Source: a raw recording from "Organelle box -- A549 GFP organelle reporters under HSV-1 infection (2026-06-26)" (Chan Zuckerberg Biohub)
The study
Live A549 human lung adenocarcinoma cells, each well carrying one GFP-tagged organelle marker, are left uninfected or given mCherry-tagged herpes simplex virus 1 (HSV-1) at MOI 3 and imaged by spinning-disk confocal every 3 h.

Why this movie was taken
It is one of 32 infected fields (wells B5, C5) for the G3BP1 marker, with 9 uninfected fields (well A5) for comparison; it was not chosen for what it shows and may be uneventful. Four panels show one field: top left, GFP-G3BP1 (a marker for stress granules), a maximum projection that may not span the cells' whole depth; top right, label-free phase reconstructed from brightfield, one plane; bottom left, the virus's mCherry, which fills infected cells, one plane; bottom right, Hoechst (DNA), one plane. Seven frames at 0, 3, 6, 9, 12, 15 and 18 h after virus was added; 0.352 µm per pixel. Fluorescence is reduced in size and shown with fixed contrast and gamma 0.7; the brightest parts can saturate. Bleaching, drift and focus are uncorrected. Cells can move, divide or detach unseen between frames, and single planes miss cells out of focus.

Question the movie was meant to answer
Do the G3BP1 signal, cell shape, viral mCherry and nuclear DNA stain change over 18 h after virus is added, and if so when and in which cells?

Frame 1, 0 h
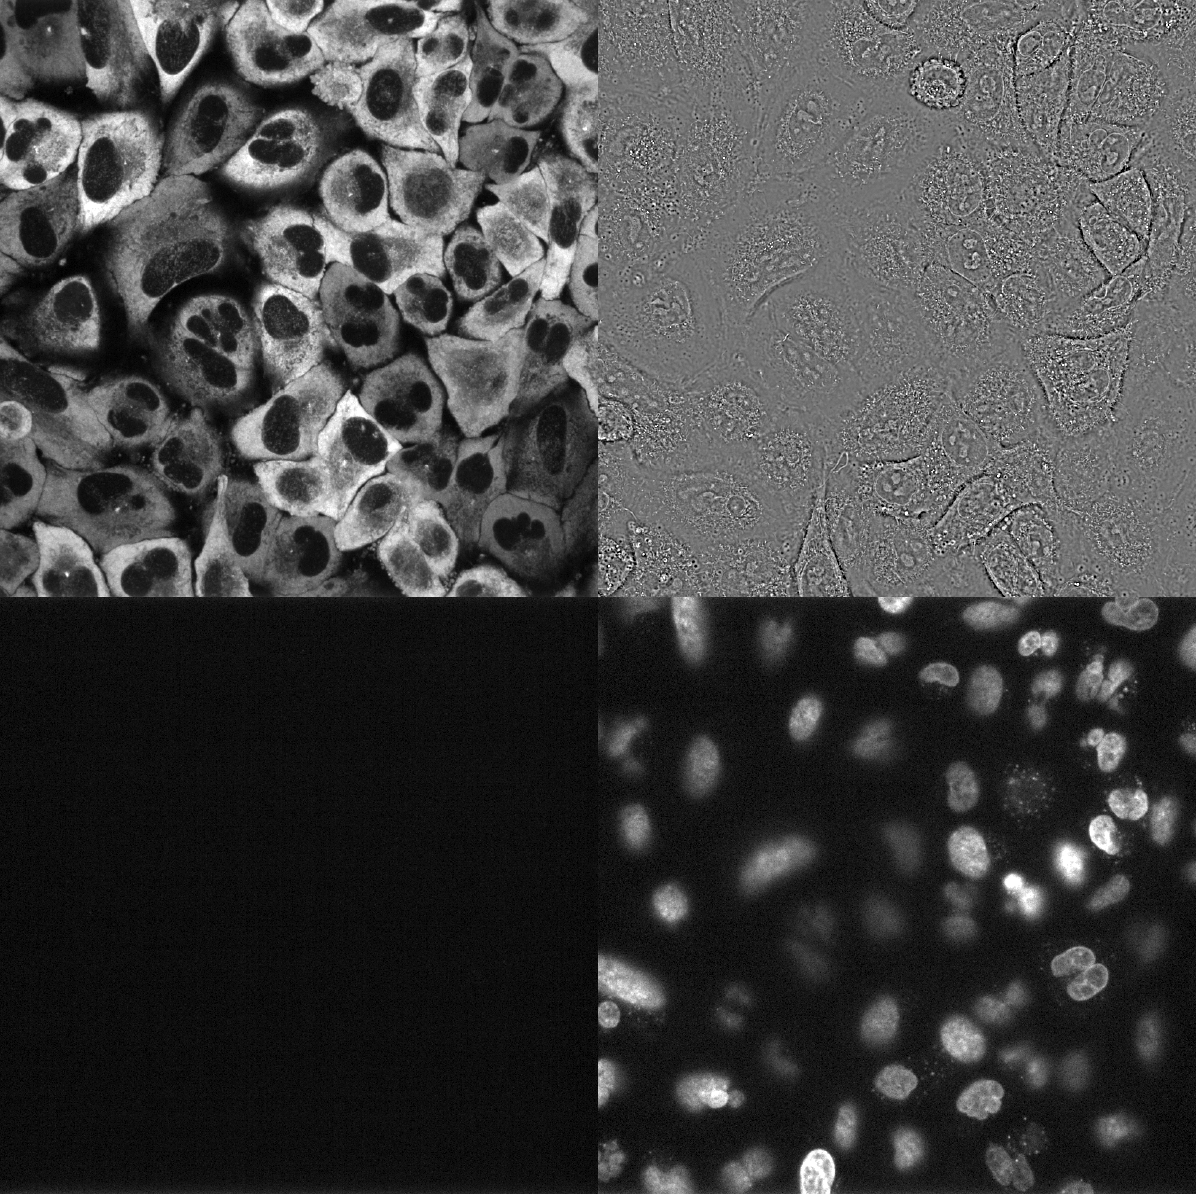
These A549 lung epithelial cells are at the start of infection, and their stress-granule machinery is mostly at rest. G3BP1 is an RNA-binding protein that normally stays dispersed in the cytoplasm. When translation initiation stalls, typically through eIF2α phosphorylation, it condenses with the released mRNA into granules. Here GFP-G3BP1 fills the cytoplasm smoothly and is largely kept out of the nuclei. Its level varies from cell to cell, probably reflecting uneven expression of the tag, and only a few cells hold an isolated bright speck, too little to call a stress response.

HSV-1 delivers its genome to the nucleus, where it transcribes, replicates and crowds host chromatin aside. In other work, the double-stranded RNA it makes can activate PKR, while viral proteins such as ICP34.5, Us11 and vhs suppress granule formation, so whether granules appear here is an open test. At MOI 3 most cells should meet at least one infectious particle, but no mCherry is detectable yet, as expected before viral genes are expressed.

The cells are mostly spread and in contact, with one rounded cell. Many nuclei are lobed or multiple before any viral expression, so that irregularity cannot later be credited to infection. Hoechst brightness also differs widely, partly because some nuclei lie out of the focal plane.

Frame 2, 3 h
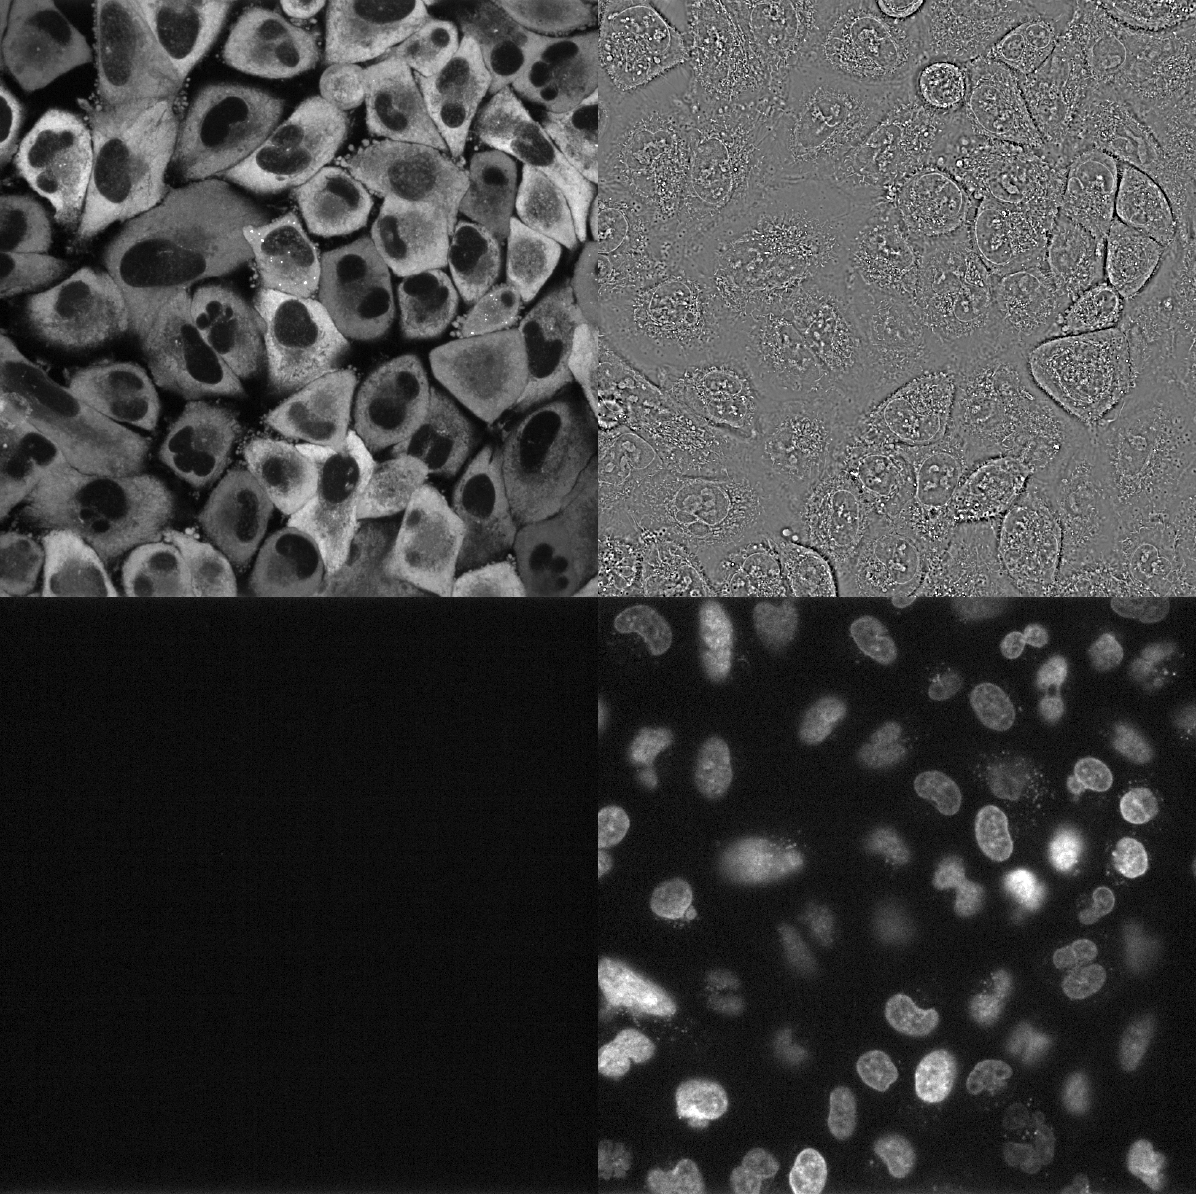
Two cells have now condensed part of their G3BP1 into a dozen or so sharp cytoplasmic puncta, while almost all their neighbours keep it diffuse. The puncta fit small stress granules, which would mean translation initiation has stalled in these cells. Both probably had smooth cytoplasm at 0 h, and one now looks small and contracted. No mCherry is detectable in either cell or anywhere else, so the movie cannot say whether infection caused the response. Early viral sensing is possible, but so is stress unrelated to the virus, and viral double-stranded RNA usually builds up later.

Several cells, including these two, are now fringed with small round beads containing GFP-G3BP1. These are probably blebs or cytoplasm left behind as edges retracted, so cell margins are being remodelled, although most cells stay spread and in contact. Nuclei show no consistent change in chromatin; the sharper rims on some probably reflect focus.

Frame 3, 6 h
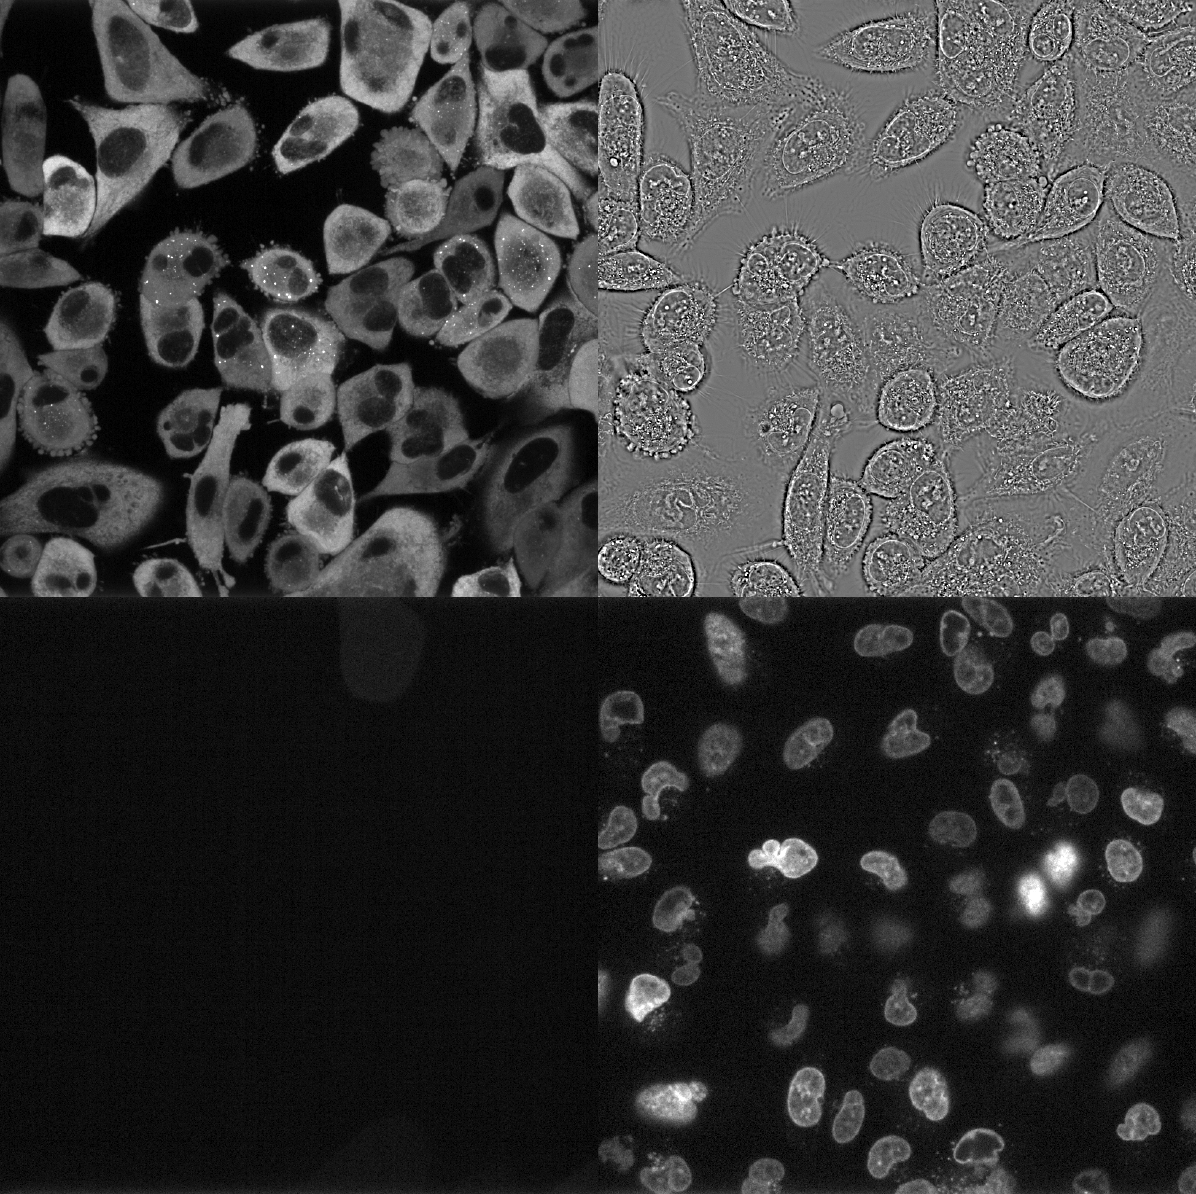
Infection is now visible in two large cells, while stress granules are spreading mainly among other cells. Viral mCherry is just detectable in these two, with a third trace at the field edge, and both contain a nucleus whose Hoechst stain is cleared from the interior and concentrated at the rim. That fits growing viral replication compartments pushing host chromatin outward. Roughly a quarter of the measurable mCherry-negative nuclei also have rims brighter than their interiors, so infection may already run ahead of the reporter, although focus could contribute.

G3BP1 stays largely diffuse in the two positives. By contrast, about ten mCherry-negative cells carry clear puncta. The two responders from 3 h still have them, so their granules have either persisted or re-formed. The negative cells may be infected below detection, sensing the virus early, or stressed otherwise. Viral suppression of granules could explain the split, but two faint cells cannot establish it.

The sheet has also opened up: many cells contracted and rounded, leaving wide gaps, fine retraction fibres and beaded margins. Loss of adhesion extends well beyond granule-bearing cells, so granules alone do not account for it; early infection or a shared stress is possible.

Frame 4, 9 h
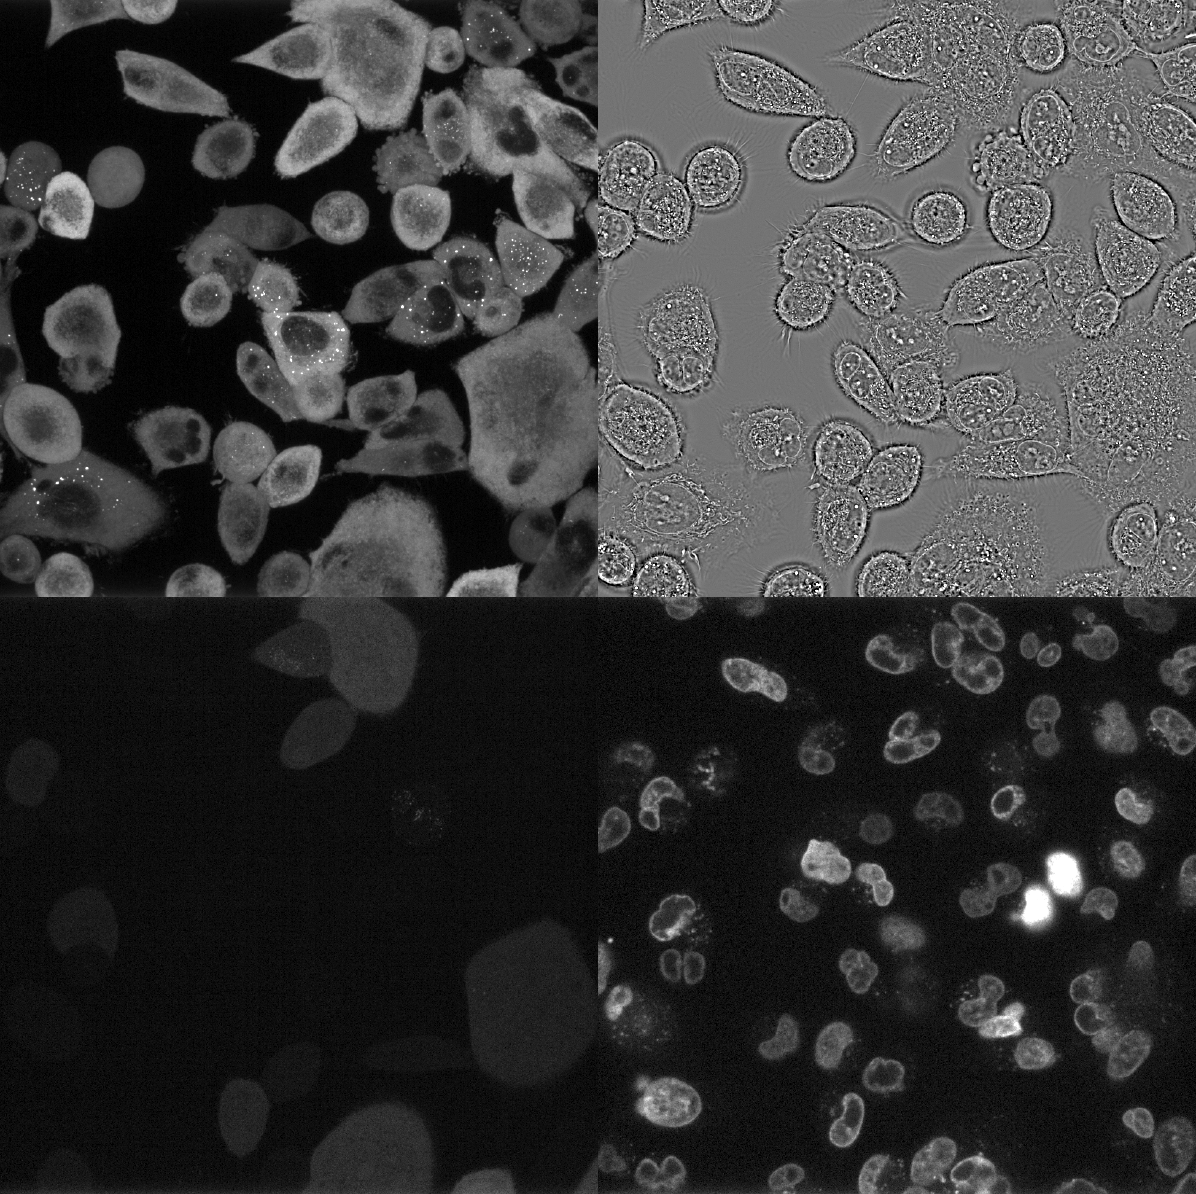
Detectable viral gene expression has spread from the first few cells to about sixteen, several still faint, and the split between infected and stressed cells largely holds. Most mCherry-positive cells keep G3BP1 diffuse, while granules persist in earlier responders and appear in new ones, including a spread cell whose cytoplasm was smooth at 6 h. This fits viral proteins blocking granule assembly. One dimly mCherry-positive rounded cell does carry clear granules, so expression and granules can coexist, perhaps when suppression is late or incomplete.

Several mCherry-positive cells have nuclei with hollow interiors and sharp Hoechst rims, consistent with replication compartments displacing chromatin. In one of them mCherry is mostly in discrete dots rather than diffuse, perhaps virus-related assemblies. Two granule-bearing cells instead have intensely Hoechst-stained nuclei, brighter than at 6 h, perhaps from chromatin compaction or greater dye entry.

More cells have rounded, with or without mCherry, and the sheet is more broken up. Rounding stacks cytoplasm over nuclei in projection, so their weaker G3BP1 shadow need not mean nuclear entry. One smooth sphere with thread-like DNA may be in mitosis, though nuclear breakdown is possible.

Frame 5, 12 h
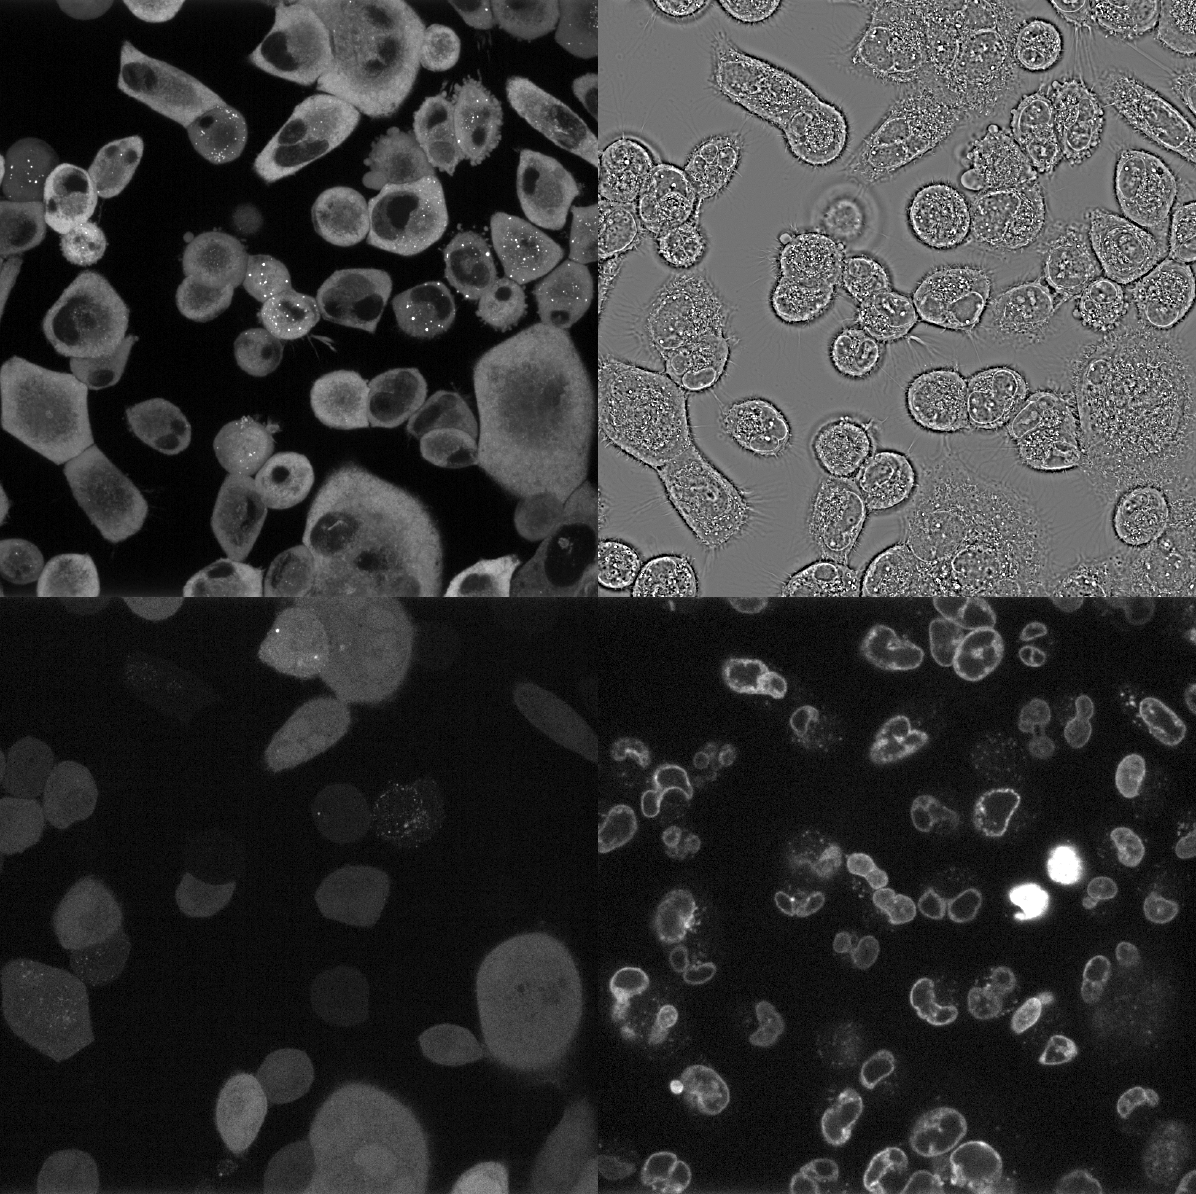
Viral gene expression has both spread and strengthened: roughly thirty cells now carry mCherry, and the earliest positives are brighter. Their G3BP1 remains mostly diffuse, with no granule wave as expression rises. The rounded exception from 9 h still holds granules despite brighter mCherry. The cell with dotted mCherry, whose nucleus is hollow, has also gained small granules, and its dots now lie around the nucleus, so suppression is not absolute. Granules persist in mCherry-negative cells, including the two with intensely Hoechst-stained nuclei, and have newly formed in a rounded negative cell.

The spread cell that gained granules by 9 h has lost them while contracting, yet shows no clear mCherry. Its stress may have eased, or viral suppression may precede detectable reporter, so the mCherry split is not a simple switch.

Contraction continues: cells now cover about 54% of the field, down from about 61% at 9 h. Several infected nuclei show clearer interiors and patchy Hoechst rims, consistent with expanding replication compartments. Sharper G3BP1 exclusion across many nuclei may be partly focal. Near the former thread-like-DNA sphere, cells hold clusters of small nuclei, which would fit abnormal mitotic exit, though their lineage is uncertain.

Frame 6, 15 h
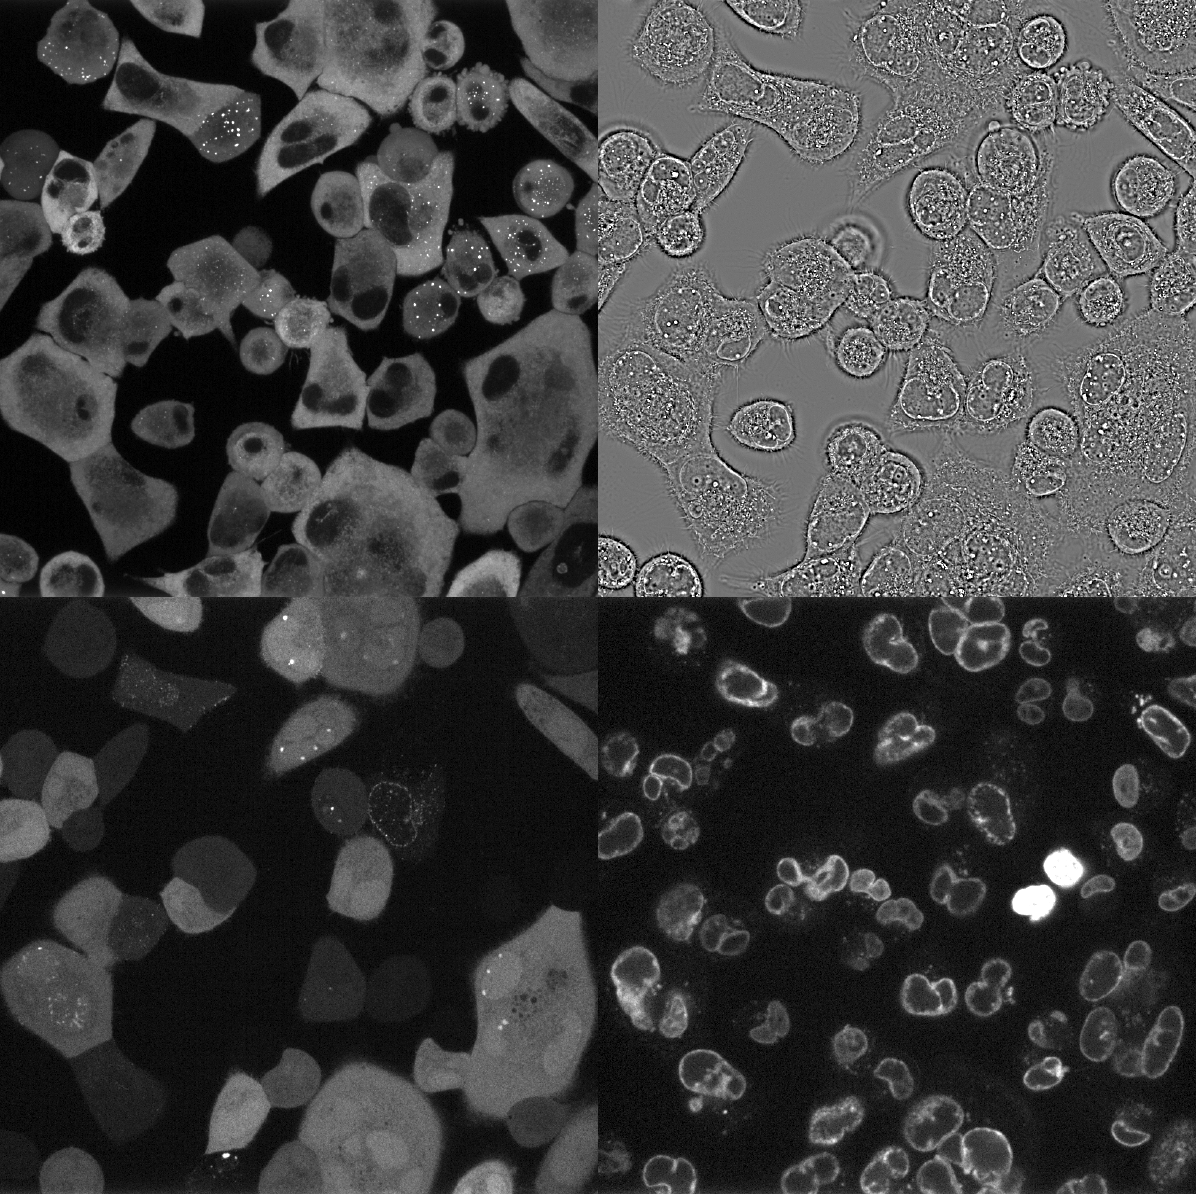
Viral expression is still spreading, to roughly forty mCherry-positive cells, and most of the earlier positives are brighter and still hold G3BP1 diffuse. Bright mCherry foci are now prominent in several, possibly viral protein assemblies or degradative compartments. In the cell with little diffuse mCherry, the dots have sharpened into a ring around its hollow, bead-rimmed nucleus, perhaps virus-related material at the envelope, and its G3BP1 granules have increased. A rounded, plainly mCherry-positive cell at the field edge also carries many granules.

Granules remain dynamic. They have grown prominent in an mCherry-negative cell touching a speckled positive one, and appeared in a rounding negative cell. Two others have largely lost theirs, one of them with just a trace of mCherry, so recovery or suppression around reporter onset both remain possible. The two cells with intensely stained nuclei keep granules without mCherry.

Many contracted cells, including positives, have flattened and regained contacts, raising cell cover from about 54% to 64% of the field, so the earlier rounding was partly reversible and not simply terminal viral damage. Hollow, rim-stained nuclei remain common, consistent with continued replication, including in mCherry-negative cells that may be infected below detection.

